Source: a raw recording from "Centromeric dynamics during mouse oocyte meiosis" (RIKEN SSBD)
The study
The dataset holds confocal time-lapses of mouse oocytes in meiosis, concerning SUMO, PIAS ligases, Sgo2 and PP2A at centromeres, and centromeric cohesion.

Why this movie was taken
It is one of several recordings of oocytes expressing a construct known only from its folder name, UBC9, the SUMO-conjugating enzyme; others in the collection show tagged SUMO2 or SUMO3. Nobody chose it for what it shows, so it may be uneventful. Green is probably tagged UBC9; magenta is not named for this set and is probably H2B-mCherry, marking chromosomes. No treatment is stated. It is one of two recordings in the session, probably consecutive parts. Each of 112 frames is a maximum projection of 10 planes 2.7 µm apart, so depth is lost; frames are about 6.62 min apart, from 0 to 734.4 min. The meiotic stage at time 0 is not recorded. The field is 30 µm wide, 0.085 µm per pixel. Whole-field jumps are probably the microscope re-centring. Images are smoothed, gamma 0.8, with one fixed contrast per channel; a weak channel can show mostly background, and bleaching is uncorrected.

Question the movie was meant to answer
Where is the green signal relative to the chromosomes, and do its level and distribution change as the chromosomes are followed over time?

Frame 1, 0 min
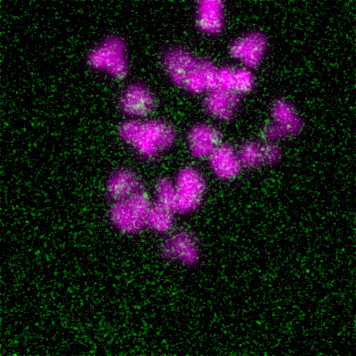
A mouse oocyte enters meiosis I with 20 bivalents, each a pair of homologs tied by crossovers and by cohesin along the sister arms. In prometaphase, microtubules gather and biorient them. At anaphase I, separase cuts arm cohesin while, in work on other oocytes, Sgo2 and PP2A shield centromeric cohesin so that sisters stay together until meiosis II (PMC5612927). UBC9 is the sole E2 enzyme that passes SUMO to substrates, often with a PIAS ligase setting the target, so its location may mark where chromosome or centromere proteins are being modified. The recording asks whether UBC9 concentrates there, and whether that changes as division proceeds.

Here the chromosomes, marked probably by H2B-mCherry, are already condensed into compact, separate bodies, some overlapping in projection, and one runs out of the field. They lie scattered over roughly 20 µm, with no plate and no segregated sets. That fits early prometaphase I, probably soon after nuclear envelope breakdown, though the envelope and spindle are unlabelled and the stage is my inference. The presumed UBC9 signal is barely above background in the cytoplasm but gathers on chromosomes as about nine small foci that stand clearly above noise, mostly at tips or edges. Mouse centromeres are near chromosome ends, so these could be centromeric, but without a kinetochore marker that remains a guess.

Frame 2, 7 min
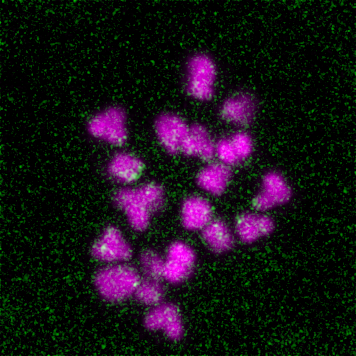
The bivalents keep almost the same arrangement, so the chromosomes have not begun to congress over these 7 minutes. All shifted together when the field jumped, probably through re-centring, which also brings the cut-off chromosome fully into view and shows the group spanning about 24 µm. Relative to one another they moved only about a micrometre or less and turned slightly; two neighbours on one side came slightly apart. This suits early prometaphase I, when in mouse oocytes microtubules are still organising without centrosomes and stable kinetochore attachments are few, but slow positioning inside a still-intact nucleus is not excluded.

The presumed UBC9 foci reappear at matching places and are more numerous: about a dozen bivalents now carry one, often at a tip or edge, and a few carry two close together. The rounded bivalent on one side keeps the strongest. Nearly all clear foci lie on chromosomes rather than in the cytoplasm, so they are real local enrichment. H2B brightness is unchanged, which argues against a simple focus shift, though rotation could still uncover more of them. Their link to centromeres remains a guess.

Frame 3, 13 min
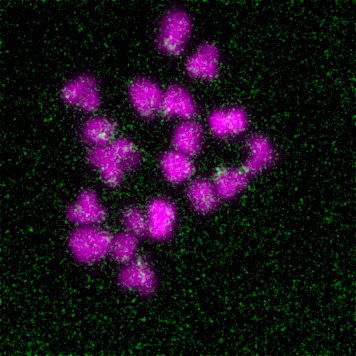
The bivalents now move partly independently, yet do not gather into a plate. After allowing for the whole-field jump, most shifted by about 1 µm or less, but one bright bivalent moved nearly 2 µm outward, away from two inner neighbours. Two bivalents that overlapped now lie side by side, while two central ones drew together until they touch. The group still spans about 24 µm. Such uncoordinated moves probably reflect brief, unstable microtubule contacts or pushing along chromosome arms in early prometaphase I. They make slow positioning in an intact nucleus somewhat less likely, but without a spindle marker do not exclude it.

Presumed UBC9 stays concentrated on chromosomes as discrete foci. The rounded bivalent still carries the strongest, bivalents on the outer side carry clear ones where they touch, and another sits at the end of the outlying rod. Weaker foci come and go between frames, as rotation or noise would cause, and the number does not rise further. UBC9 is therefore already on many chromosomes at this stage, rather than visibly arriving.

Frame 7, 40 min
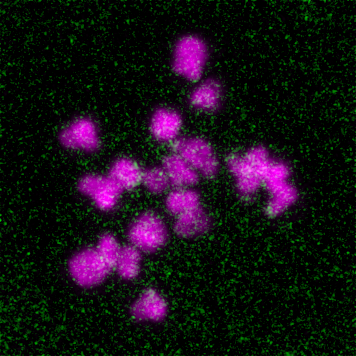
The bivalents are regrouping locally rather than congressing. Three or four on one side drew into a touching cluster, mostly between about 20 and 26 min, and then held together as an arc. Several inner bivalents also came to touch or overlap in projection, while one at the edge moved about 1.5 µm farther from its neighbours. The whole set still spans about 24 µm. In other mouse oocytes, bivalents in early prometaphase I are pushed by chromosome arm-associated motors and lateral microtubule contacts into a belt around the young spindle. These uneven moves may reflect such forces, but no belt or plate is visible.

Two presumed UBC9 sites can be followed. The rounded inner bivalent has kept a focus in every frame since the start, and the tip of the outermost bivalent in the arc carries one from about 26 to 40 min, clearest near 33 min. Such persistence rules out noise and would suit a centromere, though this remains a guess. About half as many foci stand out over the chromosomes as at 7 min, so the enrichment is beginning to weaken or spread; overlap accounts for part of this.

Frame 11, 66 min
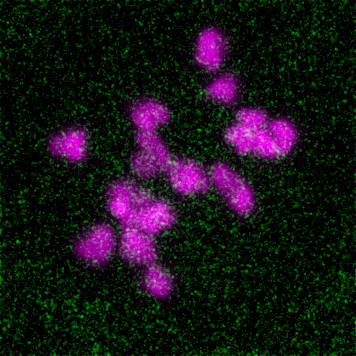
The bivalents are now being moved and turned more vigorously, but they still do not congress. The outer arc held until about 46 min, then folded into a compact clump. Over the same period one inner bivalent, seen as a curved rod at 60 min, separated by 66 min into a straight rod about 5 µm long, lying between its former neighbours and the clump. It may have been stretched along its axis by opposing pulls on its kinetochores, but turning side-on would look similar. At the far end the isolated bivalent joined its neighbours by 53 min. Yet the set still spans about 23 µm, so probably microtubules and motors are acting on individual bivalents without a common alignment. At 66 min several bivalents border a chromosome-poor space, which could be an early belt or chance in projection.

Most presumed UBC9 foci are fading: about 16 stood out on chromosomes at 40 min, but only four or five remain at 53 to 66 min. The site at the arc's tip persists at 46 min, appears at the clump's edge at 60 min and probably still marks it at 66 min, moving with the chromosome. H2B brightness is steady, so UBC9 probably leaves or spreads from most sites as the bivalents begin to move, though overlap hides some.

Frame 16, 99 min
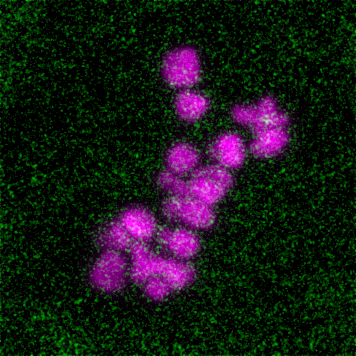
The bivalents are now gathering toward a common axis, the first sign of congression. The set narrows from a scatter about 20 µm across in both directions to an oblique band still about 21 µm long but only roughly 10 µm wide. The isolated outlier closed on its nearest neighbour from about 8.5 to 3 µm by 93 min, and the clump opened by 86 min, leaving one rounded bivalent between it and the inner group. Such independent moves argue against simple rotation of the whole set. A forming spindle is probably herding chromosomes toward its middle; the band could be a prometaphase belt seen obliquely, but is too loose for a metaphase plate.

The straight rod lasted until 79 min and then lost its elongated form, so any stretch was not maintained, or it turned end-on. The gap I suggested might be a belt has largely closed, weakening that reading.

Presumed UBC9 is clearest within the former clump at 99 min, perhaps the earlier tip site, but overlap prevents tracking it. There is no general rise on chromosomes.

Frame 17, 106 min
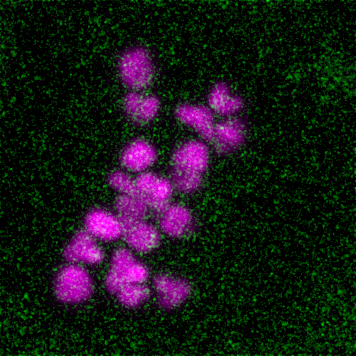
The bivalents loosen from one another rather than tightening toward a plate, so the congression I inferred at 99 min is not yet progressive. The former clump opens into three distinguishable bodies, and at the opposite end one bivalent now lies clear of the overlapping group. That end broadens from about 9 to 12 µm, while the whole band stays about 22 µm long. Local spreading suggests attachments are still unstable, with motors and microtubules repositioning bivalents individually, though tilting of the set could also uncover overlapped ones. Roughly 18 to 20 bodies can now be made out, and one near the band's end shows two lobes, as joined homologs might. Both suit intact bivalents in prometaphase I.

The presumed UBC9 signal in the clump does not resolve into one clear site as it opens, weakening my link to the earlier tip. Two small patches now mark one edge of an inner bivalent; paired centromeres are possible, but a single frame cannot establish that.

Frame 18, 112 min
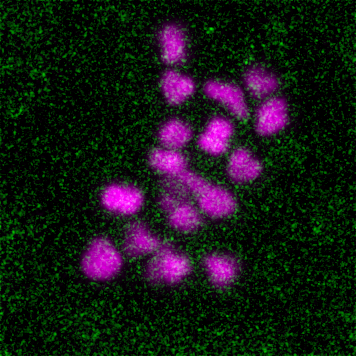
The bivalents keep spreading and swapping neighbours, so the set is still in a loose prometaphase-like search rather than congressing. After allowing for the whole-field jump, the brightest bivalent moved about 1.5 µm outward from the inner group, while one beside it moved roughly 2 µm the other way, toward the former clump. Two overlapping bodies separated to about 3.5 µm apart, and the former clump draws together again as the end bivalent moves away. That end widens from about 11.5 to 13 µm, with overall length still near 22 µm. Opposite moves by neighbours cannot come from tilting alone and fit short-lived microtubule attachments made bivalent by bivalent.

One inner bivalent now tapers into a strand about 5 µm long in total. Pulling at one end could draw out the chromatin, but a second bivalent partly behind it would look the same.

The two presumed UBC9 patches on the inner bivalent's edge are gone, so paired centromeres now look unlikely. Chromosomal signal shows no general rise.

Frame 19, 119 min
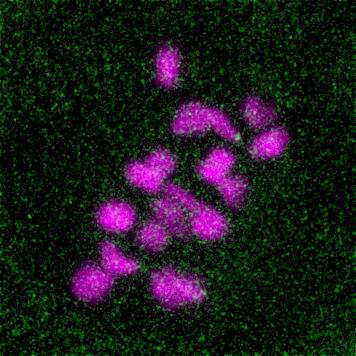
The bivalents pair off anew while the set keeps its roughly 23 µm length, so they are still being repositioned individually. Relative to the group, several moved 1.5 to 2 µm. One closed on the curved rod until they touch, leaving the outermost bivalent more isolated, and another met its neighbour at the opposite end. That end narrows to about 11.5 µm, so its earlier widening was a fluctuation rather than sustained spreading. Such reversals suit lateral or short-lived microtubule attachments, without stable biorientation.

The tapered bivalent keeps its strand, now about 6 to 7 µm in total, although a neighbour drew away and exposed a dim body beside it. This mildly favours a persistent elongated chromosome over chance overlap, but a second bivalent lying behind remains possible.

Small presumed UBC9 patches appear at the free ends of the curved rod and of one bivalent in the new pair. Those positions would suit mouse centromeres, but one frame cannot separate recruitment from noise or focus. Other bivalents show no clear rise.

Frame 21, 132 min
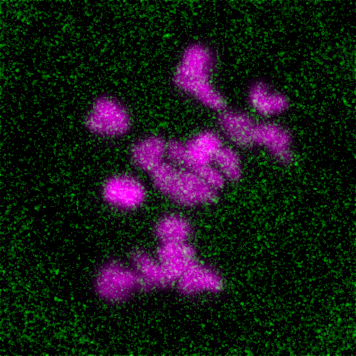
The bivalents are being shuffled over longer distances, so the spindle is still searching and congression has lost ground. The bright touching pair beside the inner group split: its members lay 1.8 µm apart, then 3.6 µm at 126 min and about 4.6 µm now. One travelled roughly 5 to 6 µm outward, faster than most earlier moves, perhaps by motor-driven transport along a microtubule. It now lies outside the band I described at 99 min. The curved rod and its partner also parted, one touching the former outermost bivalent, the other nearing a side pair. A rounded inner bivalent joined the group at the opposite end. Overall length remains near 22 µm.

The thin strand merged into a broad, dim mass by 126 min and is not distinct now, weakening my persistent-elongation reading.

At 126 min presumed UBC9 again marks a few definite sites, on the bivalent beside the side pair and on the side pair itself, so the rod-end focus of 119 min was probably real. One member of the side pair still carries a focus at 132 min, and weaker ones lie on the end group. These are far fewer than the foci of the first 40 min, so UBC9 now seems to hold at only a small number of chromosome sites, or too weakly to see at the rest.

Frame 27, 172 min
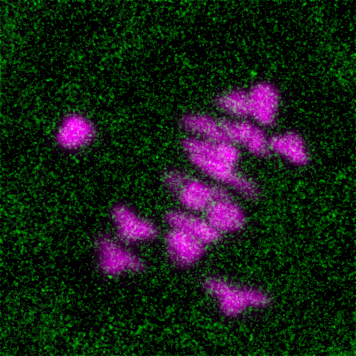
Most bivalents are now congressing and turning onto a shared axis, the strongest sign so far that they are gaining bipolar attachments. The loose groups merge into an oblique band, with the main change between 152 and 159 min, when a bright bivalent lying beside the inner group joins it. That band stays compact, while at 172 min one bivalent comes out of the clump at its end. Several bivalents now lie as nearly parallel rods crossing the band, as expected if sister kinetochore pairs on opposite homologs are pulled toward opposite poles. The spindle axis would then run across the band, though the spindle is unseen. The lost ground I described at 132 min was temporary.

Two bivalents remain outside on opposite sides: a rounded one about 9 µm from its nearest neighbour, and a three-cornered one about 6 µm away. They may be near opposite poles, not yet bioriented.

Presumed UBC9 foci are almost gone from the chromosomes as the band forms, while the cytoplasmic signal has about doubled since the first frames. H2B brightness is unchanged, so continuing expression explains the rise better than imaging depth.

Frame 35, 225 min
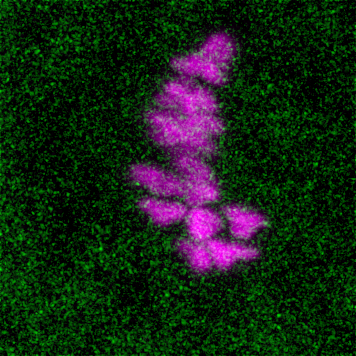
The last stray bivalents reach the band, so congression in prometaphase I is nearly complete, though the plate is still uneven. The rounded outlier stays off the band until 205 min, its edge about 5 to 7 µm away. The gap then shrinks from about 6.5 to 2.3 µm within a single 7-min interval. By 218 min it is a rod about 5 µm long with one end nearly at the band, and by 225 min a similar rod, probably the same bivalent, lies against the group. Probably its homologs faced one pole until a kinetochore caught microtubules from the other, or a motor carried it along neighbouring fibres; the longer shape fits tension, but turning side-on would look alike.

The three-cornered bivalent and the side pair joined gradually. The three-cornered one lay off the band's end, not beside it, so my opposite-pole reading was wrong for it. The band remains about 20 µm long.

Presumed UBC9 marks one outward tip faintly at 225 min, where a poleward centromere might lie, but one frame cannot show recruitment.

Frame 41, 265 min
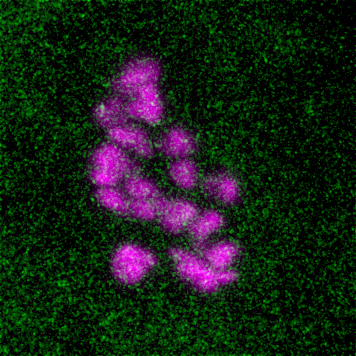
The bivalents first tighten into their narrowest band yet, then appear to open into a loose belt, probably because the spindle turns. Between 232 and 245 min the band is about 20 µm long and locally about 7 µm wide, with many bivalents lying as parallel rods across it, as biorientation would produce. From 251 min bodies emerge along one side, and by 265 min three rounded ones border a chromosome-poor space while the whole set spans about 12 µm. Rods becoming round, with several bivalents uncovered together, suit a prometaphase belt seen more along the spindle axis. Some bivalents may instead have lost alignment: the bright rounded one at the end now lies about 5 µm from its neighbour.

Anaphase I is unlikely, because the bodies have not split into two matching sets. My 225 min reading of nearly complete congression may therefore partly reflect an edge-on view.

Presumed UBC9 marks an outer tip at 225 and 232 min and the edge of a dim bivalent at 265 min, but no site persists throughout and there is no general rise.

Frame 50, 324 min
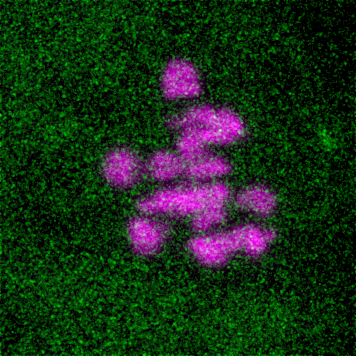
The bivalents regroup into roughly parallel tiers but still do not form a plate. Those bordering the chromosome-poor space move inward and largely close it by 304 min, when several lie end to end in a bar about 12 µm long, too long for one bivalent. The bar turns by roughly 20 to 30° with its neighbours, probably as the spindle rotates, then breaks as one body parts at 324 min. If the rods lie along the spindle axis, bivalents are spread along it rather than held at its equator, as unstable attachments would allow. The set shortens from about 20 to 17.5 µm and broadens to 15 µm, while one end bivalent separates by 304 min.

The bright rounded bivalent returned to about 3 µm from its neighbours by 278 min, so its earlier separation was brief; the open belt I suggested at 265 min is also not sustained.

Presumed UBC9 shows no lasting chromosomal site, while its cytoplasmic level keeps rising at steady H2B brightness. A faint patch about 6 µm from the nearest chromosome is present from 311 to 324 min and could be a spindle-pole or cytoplasmic accumulation, or an aggregate.

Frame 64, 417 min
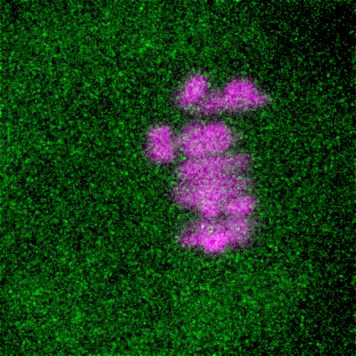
The bivalents congress into their most compact band so far, as expected when most kinetochore pairs have gained bipolar attachments in late prometaphase I. The tiers stay spread until about 384 min, when the main group tightens quickly by 404 min. A bright two-lobed bivalent beside it is no longer distinct by then, probably drawn in. The set shortens from 17.5 to about 15 µm, and its body is now only about 7 µm wide, with rods crossing it. The axial spread I inferred at 324 min has thus largely been corrected. Edge-on viewing may contribute, but the band is also shorter than at 232–245 min.

The lateral outlier closes from about 5 to 4 µm from its neighbour, centre to centre, between 404 and 417 min, but remains off the band. A small end group is still separated by a narrow gap. Nothing has split into two sets, so there is no sign of anaphase I.

The presumed UBC9 patch away from the chromosomes can be followed to 351 min but is not seen from 357 min, so it was transient or left the imaged depth. The cytoplasmic signal has risen steadily, to about four times its level in the first frames, while H2B has not brightened, as continued expression would produce. Chromosomes carry no foci as they align.

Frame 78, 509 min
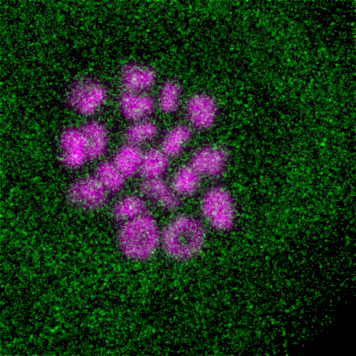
The spindle probably turns so that its plate swings from edge-on to nearly face-on, showing how orderly bivalent alignment has become. The lateral outlier touches the band by 430 min, completing its congression. The band then broadens from 450 min and by 496 min is a disc about 15 to 17 µm across, close to the earlier band length, so rotation explains this better than dispersal. About 20 separate bodies now count out, as expected for intact bivalents, with no sign of anaphase I. They occupy the disc's centre as well as its rim, favouring a metaphase I plate over a hollow prometaphase belt. Two large bivalents sit at one edge; one keeps a central hole from 496 to 509 min, perhaps a ring held by two crossovers.

Presumed UBC9 shows no consistent site or rise on these well-separated bivalents. However, poleward centromeres would now lie along the viewing axis, so a weak centromeric signal could be hidden. The cytoplasmic signal stops rising and falls by about a fifth after 443 min; H2B dims too, so the chromosomes have probably moved deeper rather than UBC9 being lost.

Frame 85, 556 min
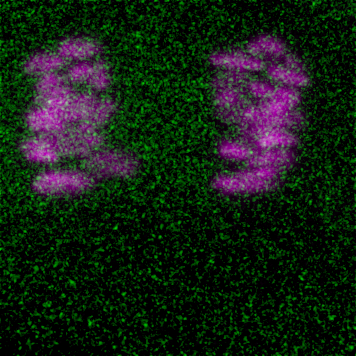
The oocyte enters anaphase I: homologs part and move to opposite poles, probably after APC/C activation let separase cut arm cohesin. From 516 to 543 min the disc first narrows to a band about 9 µm wide and 17.5 µm long, with bivalents crossing it, so the plate turned back to edge-on, supporting my metaphase I reading. By 549 min the mass has broadened to about 13 µm and gaps open through it. By 556 min two similar sets lie about 16 µm apart, centre to centre, so most of the separation took under 7 minutes.

Many chromosomes are now rods along the division axis, as expected if kinetochores lead and arms trail. One dim body extends several micrometres inward from its set; it may be lagging, or just a long trailing arm. Sisters cannot be resolved, so centromeric protection remains inferred.

Presumed UBC9 forms no discrete foci on the sets, but it fills the space between them at about twice the level of the cytoplasm just beyond the spindle's flank, and extends over both sets. That zone matches the anaphase spindle, so UBC9 may associate with it, or organelles may be excluded there and leave more room for soluble protein.

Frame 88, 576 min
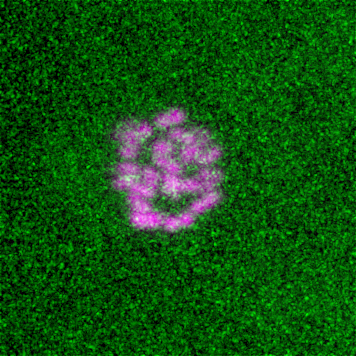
The oocyte completes chromosome segregation in anaphase I, and one homolog set then compacts without visibly decondensing, as expected when meiosis II follows without an intervening nucleus. At 562 min only the edge of the other set is still in view, with the gap between them slightly wider, so late separation is much slower than the initial split. The other set is then lost from view, probably through re-centring. Its possible laggard cannot be resolved, and neither polar-body extrusion nor which set stays in the egg can be judged.

The followed set shrinks from about 13.5 to 10 µm across. Its parallel rods become short, clustered bodies around small gaps, probably as chromosomes draw together near the pole while the set turns toward face-on.

Presumed UBC9 remains brighter between the sets than outside them at 562 min. It then rises across the cytoplasm, and H2B brightens too, so a changed imaging depth explains much of that. The chromosomes themselves now exceed their surroundings by more than they did in the metaphase band, though H2B is no brighter than it was then, and one clear focus stands out at 576 min. UBC9 is therefore probably gathering on the compacting set.

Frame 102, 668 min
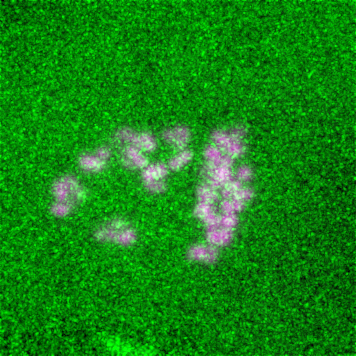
The oocyte has probably entered meiosis II: the retained homolog set goes from a compact mass to individually moving chromosomes, many of which are lining up. From 589 to 622 min the set stays about 10 µm across with blurred chromosome outlines, as chromosomes packed closely after anaphase I would appear. It loosens at 635 min, scatters by 655 min, and by 668 min most bodies form a band about 11 µm long, perhaps a young metaphase II plate edge-on. Roughly six to eight lie to one side, the farthest about 13 µm away, probably not yet bioriented. Several look two-lobed, as sisters still joined at centromeres might, though sisters are not securely resolved. This spindle-like behaviour suggests the followed set is the egg's rather than the polar body's.

Presumed UBC9 is again enriched on the chromosomes. It brightens one rim of the compact mass from about 609 min, and as chromosomes come apart at 635 to 668 min it resolves into foci, some on a single end or lobe of an isolated chromosome, as a centromere would be. H2B does not brighten, so overlap or bleed-through cannot explain this. The cytoplasmic signal also rises, probably through continued expression. A bright elongated patch, about 10 µm from the chromosomes from 655 to 668 min, might mark the cortex, a midbody remnant or the polar body.

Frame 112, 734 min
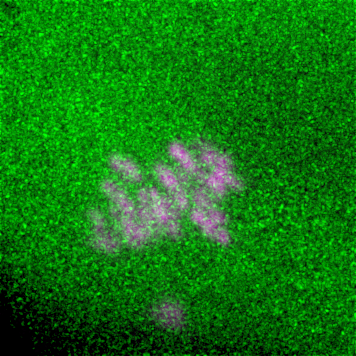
The egg's chromosomes search again and then begin to align for meiosis II, while the other homolog set reveals itself as probably the first polar body's. My young plate at 668 min did not last: by 688 min the band has opened into about 20 short, separate bodies over 17 µm. From 701 min they draw together and turn nearly parallel, and at 734 min they form a loose band about 13 µm long with rods crossing it, as sisters gaining bipolar attachments would. There is no sign of anaphase II.

The second chromatin mass enters view at 675 min; by 695 min a dark cleft lies between two cytoplasms, supporting completed division. Two small dim bodies lie in or near the cleft from 695 min, about 9 µm from the main set's centre. By 708 min they part: one nears the main set and merges with it by 721 min, while the other stays about 9 to 10 µm away to the end. The first is therefore an egg chromosome that was recovered. The second is probably one too, still unaligned, though its owner is not certain.

Presumed UBC9's bright patch caps the second mass on its egg-facing side at 675 and 681 min, favouring a midbody remnant, but is gone at 688 min though that region is still in view. Foci remain on chromosomes until 681 min and are lost by 688 min, leaving a diffuse cloud around the aligning set.

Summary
Twenty bivalents, homologs joined by crossovers and arm cohesin, must attach to opposite spindle poles before separase lets them part. In other oocytes, Sgo2 and PP2A protect centromeric cohesin for meiosis II (PMC5612927); neither is visible here. The scattered, condensed bivalents (0 min) carry presumed UBC9 foci, which thin out by about 60 min as the bivalents are shuffled individually, probably by short-lived microtubule contacts. They gather loosely by 99 min, loosen, then congress again at 152–172 min. A bivalent with its edge about 6.5 µm off the band joins it by 225 min. Looser arrangements follow, partly perhaps through spindle rotation, until a compact band forms by 417 min and a probable face-on metaphase I plate by 496–509 min. Homologs separate into two sets between 549 and 556 min. The followed set stays condensed, regains UBC9 signal, scatters after about 635 min, bands briefly at 668 min, reopens by 688 min, and forms a loose, probable meiosis II band by 734 min. A second chromatin mass and cleft (675–701 min) suggest a polar body. No anaphase II occurs.

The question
The movie answers in good part. The presumed UBC9 signal has a cytoplasmic pool and two periods of chromosomal enrichment. Foci sit on about a dozen bivalents in the first minutes, about 28 at 7 min against three in the cytoplasm; about 16 remain at 40 min and four or five at 60 min. They are nearly absent from the congressed and metaphase chromosomes (139–509 min). At anaphase (556–562 min) the zone between the sets is about twice as bright as cytoplasm beside it. Chromosomal signal then returns, with a focus at 576 min, a bright rim from about 609 min and foci at 635–681 min, gone by 688 min. H2B does not brighten in step, so overlap alone cannot explain it. Among the sister recordings, one UBC9 oocyte has similar early foci and another few. One with tagged SUMO2 has early foci and much stronger ones after anaphase I that then fade, so the pattern probably reflects sumoylation on chromosomes. SUMO2/3 is reported to concentrate at centromeres (PMC4616058), but without a kinetochore marker the sites stay unassigned. The cytoplasmic level rises about fourfold by 417 min at steady H2B, probably by continued expression, dips at 443–556 min as H2B also dims, probably through depth, then climbs to the end.

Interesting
1. UBC9 foci appear twice, early in prometaphase I and between anaphase I and prometaphase II, and fade before each alignment. This could mean that sumoylation is restricted to unaligned chromosomes. I am confident of the foci, less of the cause, because spreading or overlap may dim them. Kinetochore and SUMO markers, imaged in 3D, would test it.

2. Alignment is repeatedly gained and lost, and one bivalent closes most of a 6.5 µm gap in about 7 min (205–212 min). This could mean prolonged correction of attachments, but rotation confounds lost alignment. Labelled microtubules would separate them.

3. Two small bodies lie near the cleft from 695 min; one rejoins the egg's set by 721 min, while the other stays 9 to 10 µm away at 734 min. The second could be an unaligned egg chromosome or the polar body's. A membrane marker and kinetochore counts would test for aneuploidy.

4. Presumed UBC9 forms a bright patch at 655–681 min, finally on the egg-facing side of the second mass. It might be a midbody remnant, but could be cortex or an aggregate; confidence is low. Staining for tubulin and endogenous UBC9, with a tag-only control, would help.

